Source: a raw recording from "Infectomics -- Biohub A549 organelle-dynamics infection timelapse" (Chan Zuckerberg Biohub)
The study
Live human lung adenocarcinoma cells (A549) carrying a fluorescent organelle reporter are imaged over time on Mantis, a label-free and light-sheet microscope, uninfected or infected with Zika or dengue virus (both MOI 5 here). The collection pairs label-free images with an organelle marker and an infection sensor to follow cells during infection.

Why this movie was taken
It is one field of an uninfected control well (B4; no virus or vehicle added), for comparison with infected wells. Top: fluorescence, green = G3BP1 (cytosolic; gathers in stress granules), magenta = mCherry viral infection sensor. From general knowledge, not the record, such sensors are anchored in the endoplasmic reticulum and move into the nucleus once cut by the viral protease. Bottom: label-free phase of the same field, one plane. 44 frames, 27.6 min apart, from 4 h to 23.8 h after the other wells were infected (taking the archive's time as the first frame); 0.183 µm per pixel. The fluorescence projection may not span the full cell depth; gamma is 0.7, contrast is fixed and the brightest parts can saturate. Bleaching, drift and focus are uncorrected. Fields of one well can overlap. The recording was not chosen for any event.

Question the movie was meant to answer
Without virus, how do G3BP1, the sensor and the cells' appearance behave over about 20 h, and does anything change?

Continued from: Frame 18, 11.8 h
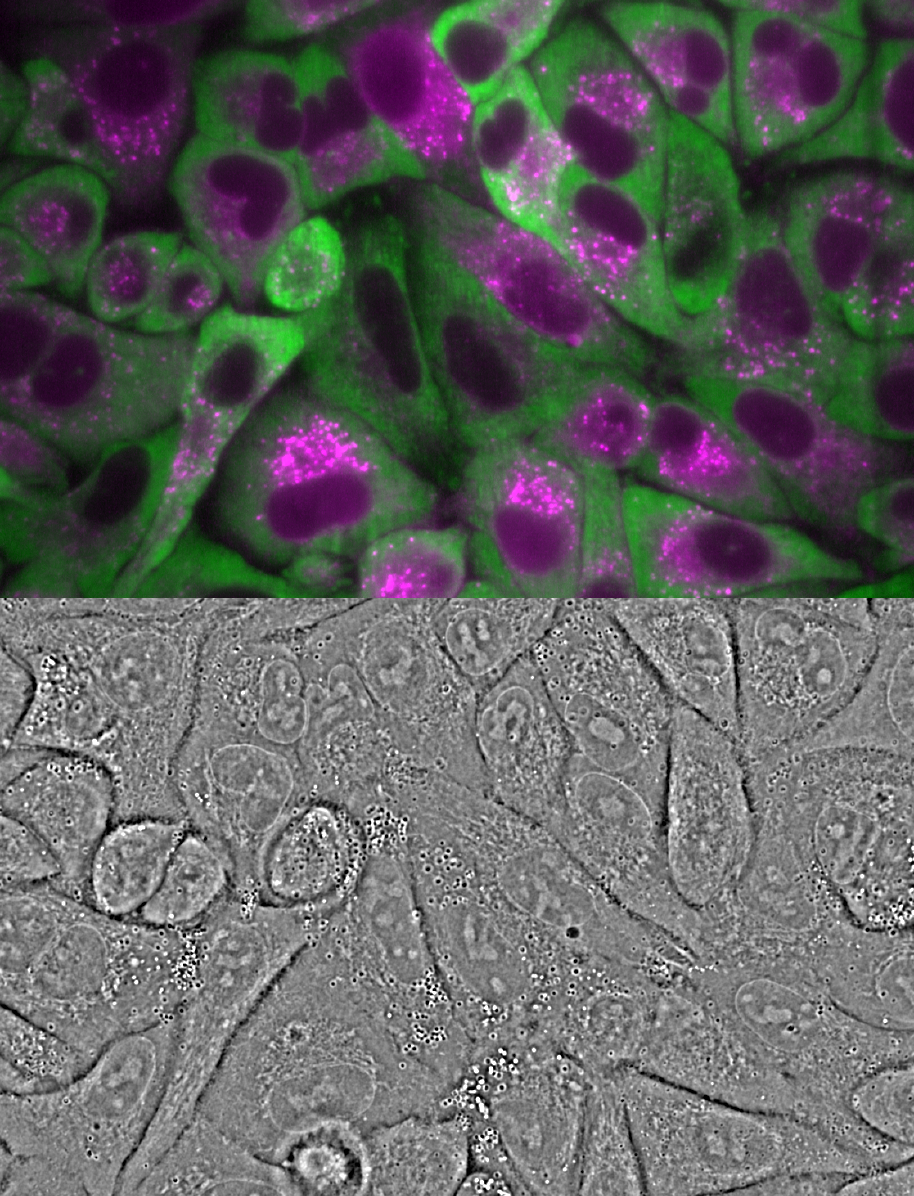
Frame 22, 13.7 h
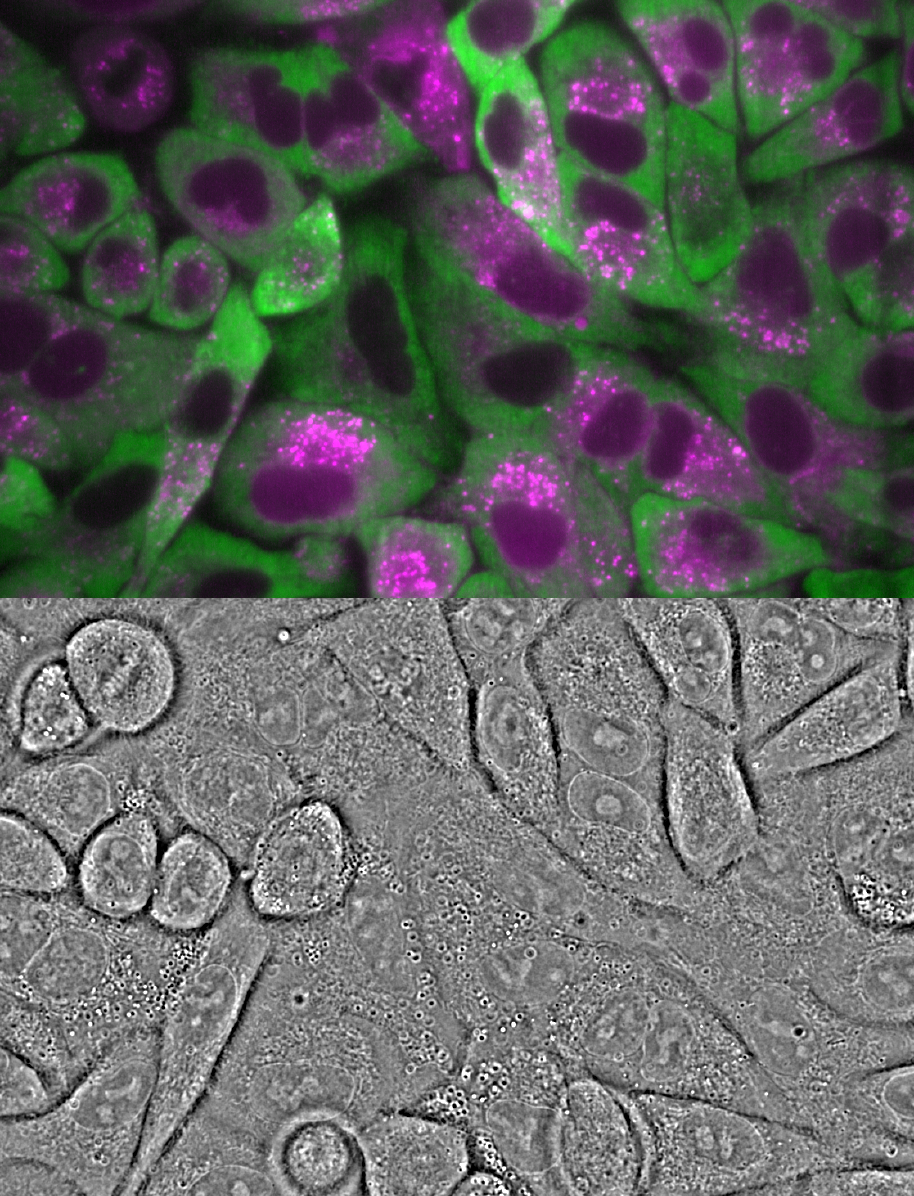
The uninfected sheet keeps entering mitosis without a stress response. The large G3BP1-poor cell at upper left remains spread with its nucleus at 13.2 h, but by 13.7 h is a sphere with a central band in phase excluding mCherry, flanked by sensor puncta: a metaphase plate. Nearby, the mCherry-rich cell near the top loses its strong nuclear signal and clear nuclear outline in the same interval, probably through nuclear envelope breakdown, though no plate is resolved. A slender cell at the lower edge also rounds at 13.7 h, with scattered puncta and no visible nucleus, another probable mitotic entry. A cell rounded at the right edge at 13.2 h gives way to a slender nucleated cell by 13.7 h, probably a daughter.

The recent pair right of centre flatten and regain distinct nuclei. The right central nucleus swings from oblique to nearly horizontal, mostly by 12.7 h, probably driven by cytoskeletal forces.

The G3BP1-rich oval grows pointed ends from 13.2 h, so it still reshapes actively, arguing against early death. Distinct stress granules remain absent.

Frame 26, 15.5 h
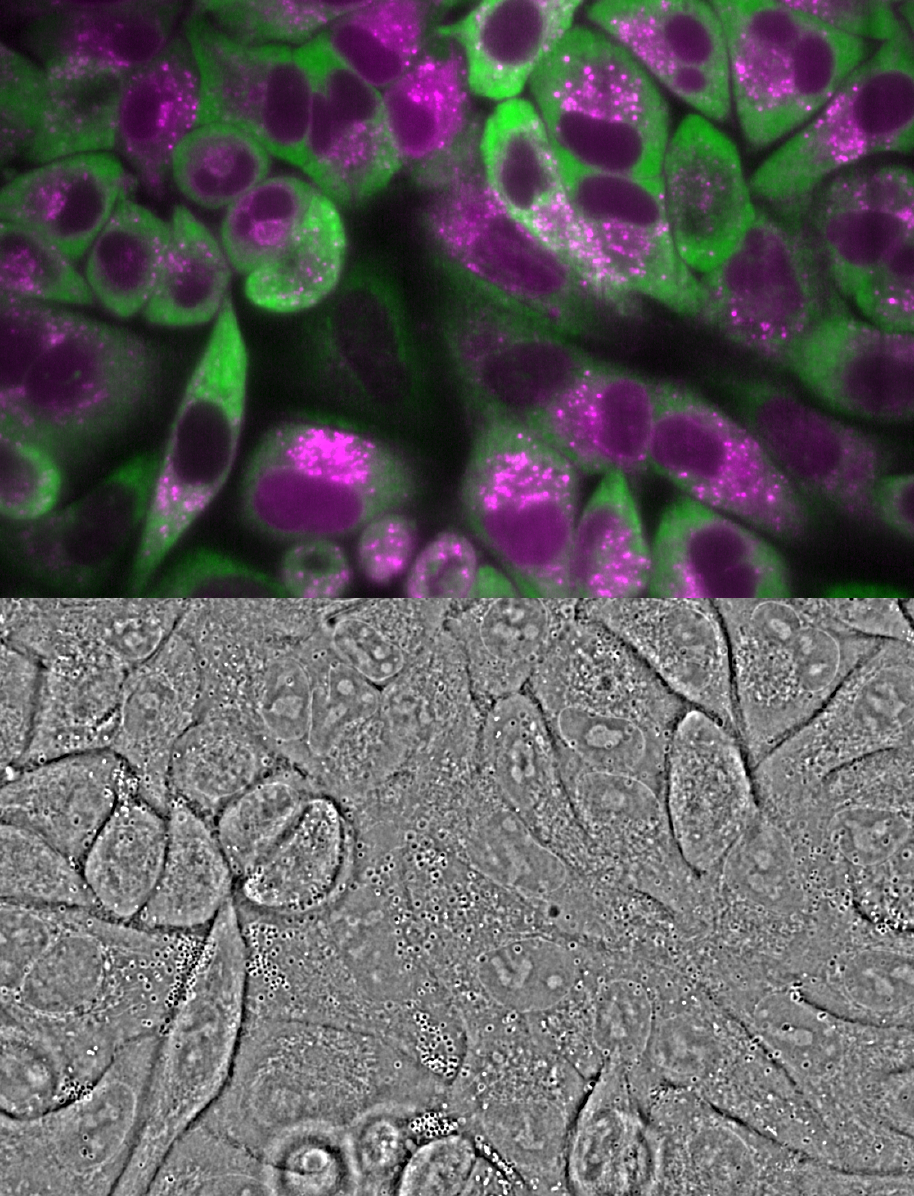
The uninfected sheet passes through a burst of division. The upper-left metaphase cell has two daughters by 14.1 h, confirming its plate. The mCherry-rich cell near the top follows by 14.6 h, so its lost nuclear signal was mitotic, and strong nuclear mCherry returns as its daughters flatten. The spread cell above the G3BP1-rich oval still has a nucleus at 14.1 h, indented beside its sensor puncta. It shows a metaphase plate at 14.6 h and two daughters by 15.1 h. The lower daughter presses into the oval cell, which bends into a crescent yet stays undivided. At the lower edge, a puncta-rich rounded cell gives way to two small ones by 15.5 h, probably another division. The slender cell that rounded farther along that edge leaves a smaller round cell by 14.1 h, with a nucleus by 14.6 h, and a second rounded outline overlaps it at 15.1 h: probably also a division, partly out of view.

G3BP1 fades abruptly in thin, spread cells between 15.1 and 15.5 h, to about a quarter in the central one, while taller cells lose much less and phase still shows the thin cells' nuclei. An upward shift of the imaged depth explains this better than protein loss or retraction. Distinct stress granules remain absent.

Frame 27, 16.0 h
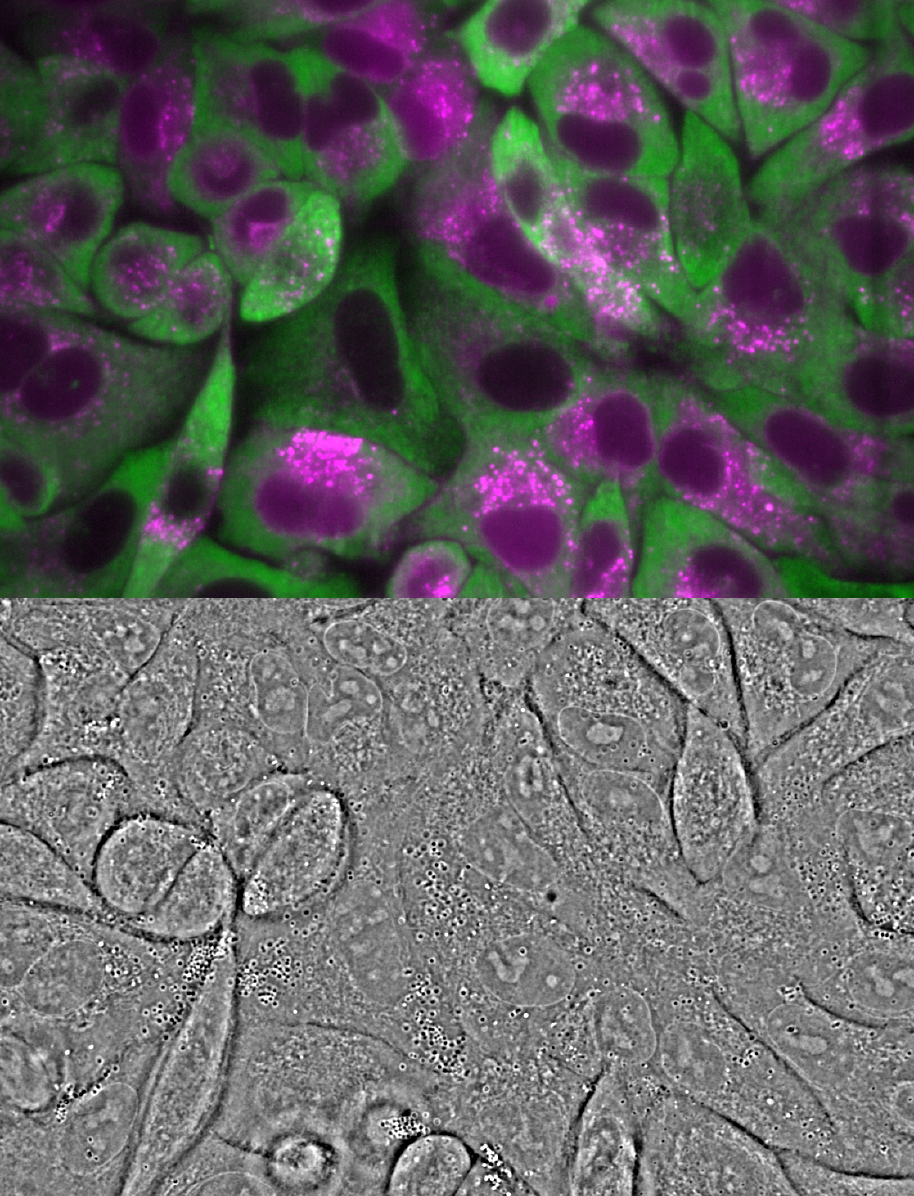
The thin, spread cells never lost their G3BP1: by 16.0 h it fills their cytoplasm again, with sharp nuclear gaps, especially in the cell below the G3BP1-rich oval. Taller cells lose brightness or nuclear clarity at the same time. This opposite change supports the depth-shift reading of the 15.5 h fading, with the imaged layer now lower again.

The small neighbouring pair at the left does change shape in phase. Their pointed ends withdraw and the two cells round up against each other across a straight contact. Neither shows a metaphase plate, so cortical tension and cohesion with crowding are likelier than mitosis. The oval cell likewise goes from crescent to half-moon as its curved contact with the daughter straightens, suggesting their cortical tensions are evening out.

At the lower edge, one small sensor-containing cell leaves the fluorescence and blurs in phase, probably because it sits above the sheet; lysis is not shown. Distinct stress granules remain absent, and nuclear mCherry shows no broad rise.

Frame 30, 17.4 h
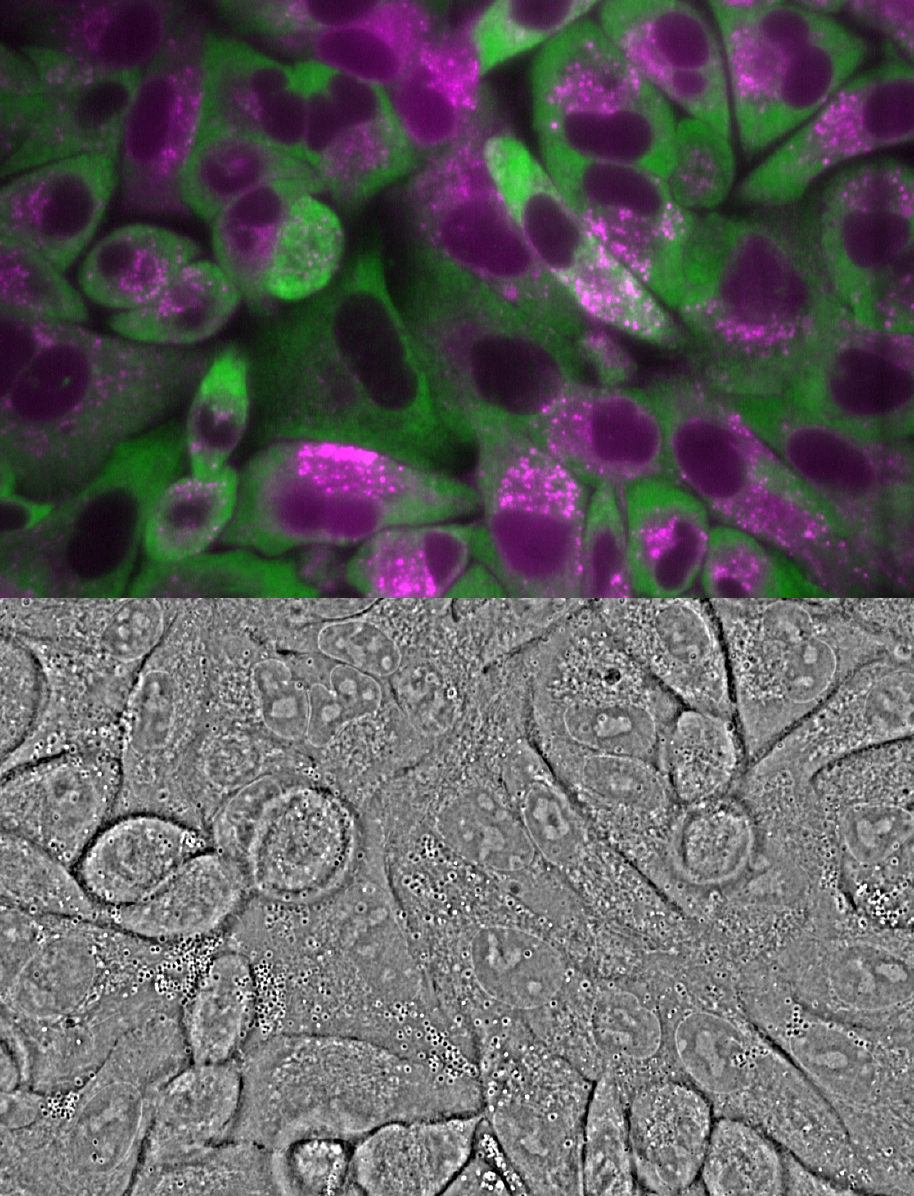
Three more uninfected cells divide almost in step, still without distinct stress granules. The slender cell at lower left and the spread cell at lower right still have nuclei at 16.0 h, round up by 16.4 h and are daughter pairs by 16.9 h. At lower right, an irregular G3BP1-poor zone in the rounded cell probably marks its chromosomes. The slender upper-right cell also shortens into an oval, becomes dumbbell-shaped by 16.9 h and is two cells by 17.4 h. Its lower daughter is clear in phase but not in fluorescence, probably sitting high, so fluorescence alone would miscount this division.

The G3BP1-rich cell pulls out of its half-moon into a haloed sphere by 17.4 h. Mitotic entry or detachment is possible, but no plate is resolved. The small pair at left elongates again without dividing, supporting reversible tension. At the lower edge, a small puncta-rich cell spreads and shows a nucleus, fitting post-mitotic recovery.

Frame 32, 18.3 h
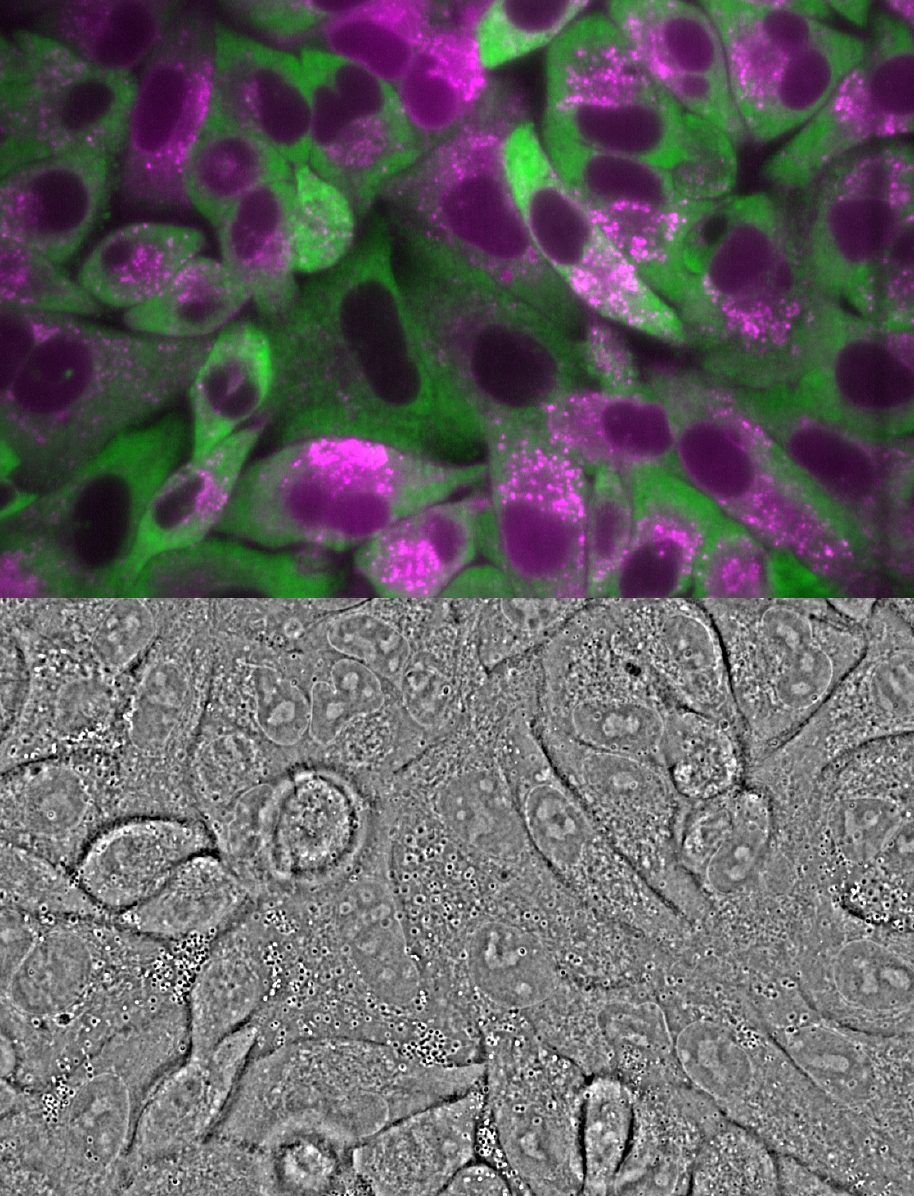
The sheet is mostly recovering from the last round of division, with no clear new mitosis and no distinct stress granules. The lower-left daughters lose their rounded outlines mainly by 17.8 h, then broaden and lengthen while their G3BP1-poor nuclei become clearer, consistent with cortical relaxation and renewed adhesion. Sensor puncta still fill a cleft in the upper one's nucleus, perhaps indenting it.

The lower-right daughters flatten too. The slender cell beside them shortens into a sharply rimmed body in phase by 18.3 h and blurs in fluorescence. It is probably being squeezed upward, though mitotic entry remains possible, since no plate is visible.

At upper right, the lower daughter changes from a sphere to an oval with visible nucleoli, supporting post-mitotic recovery. Its upper sister becomes irregular and granular in phase.

The G3BP1-rich sphere regrows a pointed upper end without a plate or division, weakening mitosis again; it stays haloed, so partial lifting with active reshaping fits better.

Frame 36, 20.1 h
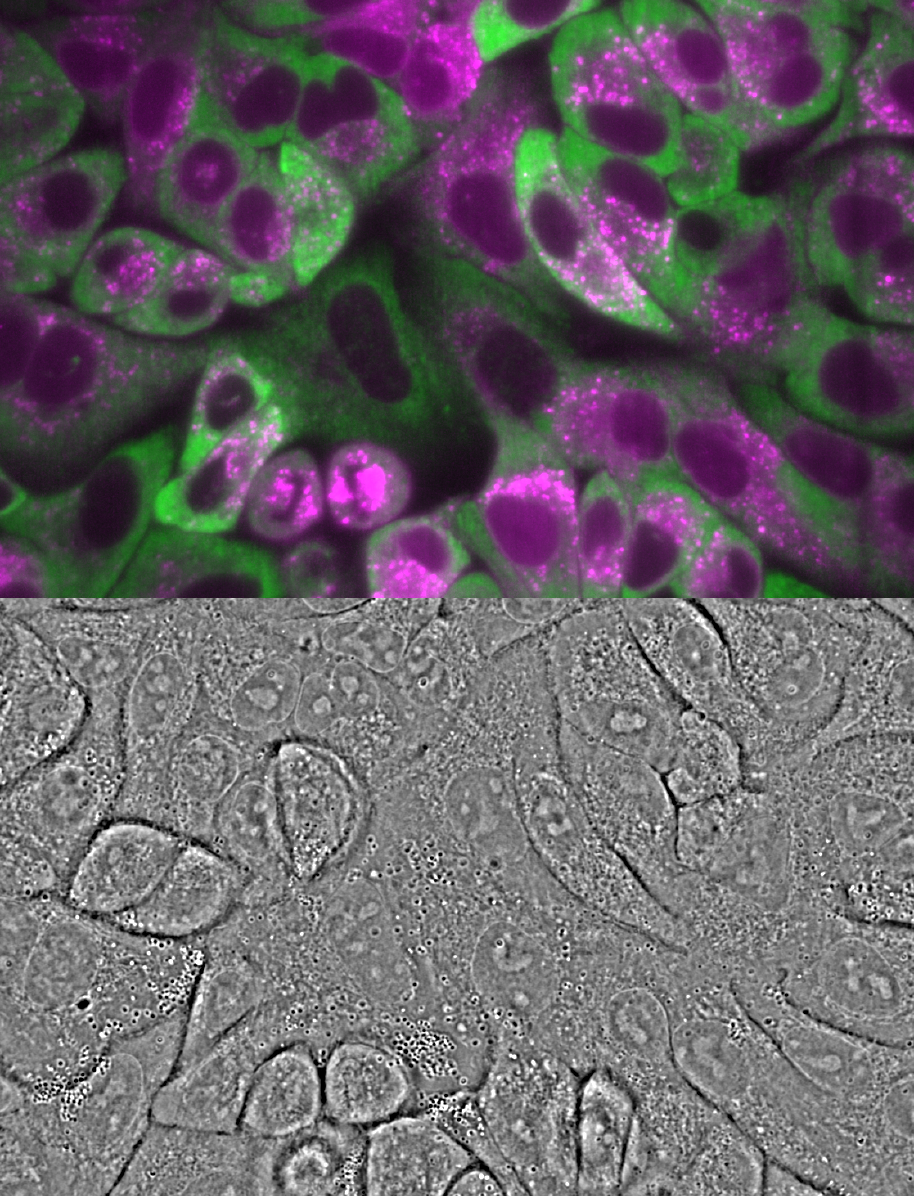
Another uninfected cell divides while the rest of the sheet stays unstressed. The large cell with the dense cap of sensor puncta still has strong nuclear mCherry at 19.2 h. By 19.7 h it has drawn in its long extension, lost that nuclear signal and scattered its puncta around an irregular zone poor in both markers, probably its condensed chromosomes. By 20.1 h it is two compact daughters, so entry and cytokinesis fit within about an hour. The right daughter shows brighter, more massed puncta, but both contain dark bands, probably chromosomes not yet in re-formed, mCherry-importing nuclei.

The G3BP1-rich cell loses its halo and becomes lens-shaped with two pointed ends, resettling without dividing. The squeezed slender cell at lower right regains a clear G3BP1-free nucleus, so my mitosis option there is unlikely. The small pair at left round up against each other again by 19.2 h, with nuclei still visible, another non-mitotic shape cycle.

Distinct stress granules remain absent, and nuclear mCherry shows no broad rise.

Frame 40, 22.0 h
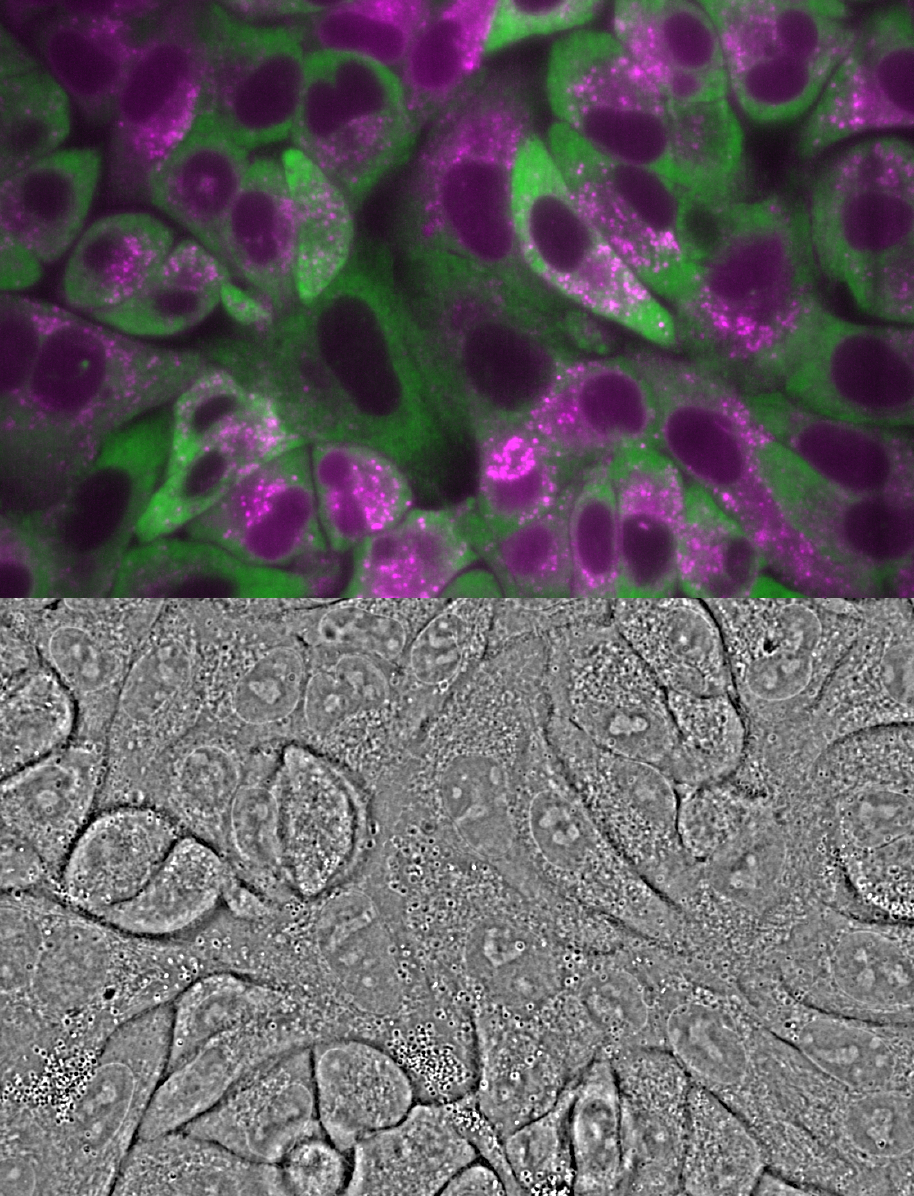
One more uninfected cell divides, and it shares its sensor compartments unequally. The puncta-capped cell near the lower edge still has its mCherry-filled nucleus at 20.1 h. By 20.6 h that nuclear signal is gone and puncta flank a central zone poor in both markers, probably condensed chromosomes. By 21.0 h there are two daughters, which then re-spread. Nuclear mCherry returns to both by 22.0 h, but the upper daughter carries a dense puncta cap and its sister very few. The imbalance persists across frames, so real partitioning bias is likelier than depth alone.

In the preceding daughter pair, nuclei re-form around the massed puncta. The right nucleus remains deeply cleft, as if those compartments obstruct or indent it during reassembly.

The G3BP1-rich cell narrows in fluorescence at 21.0 h and widens again while its phase outline barely changes, and thin cells brighten meanwhile; a depth shift explains both. Distinct stress granules remain absent, with no broad rise in nuclear mCherry.

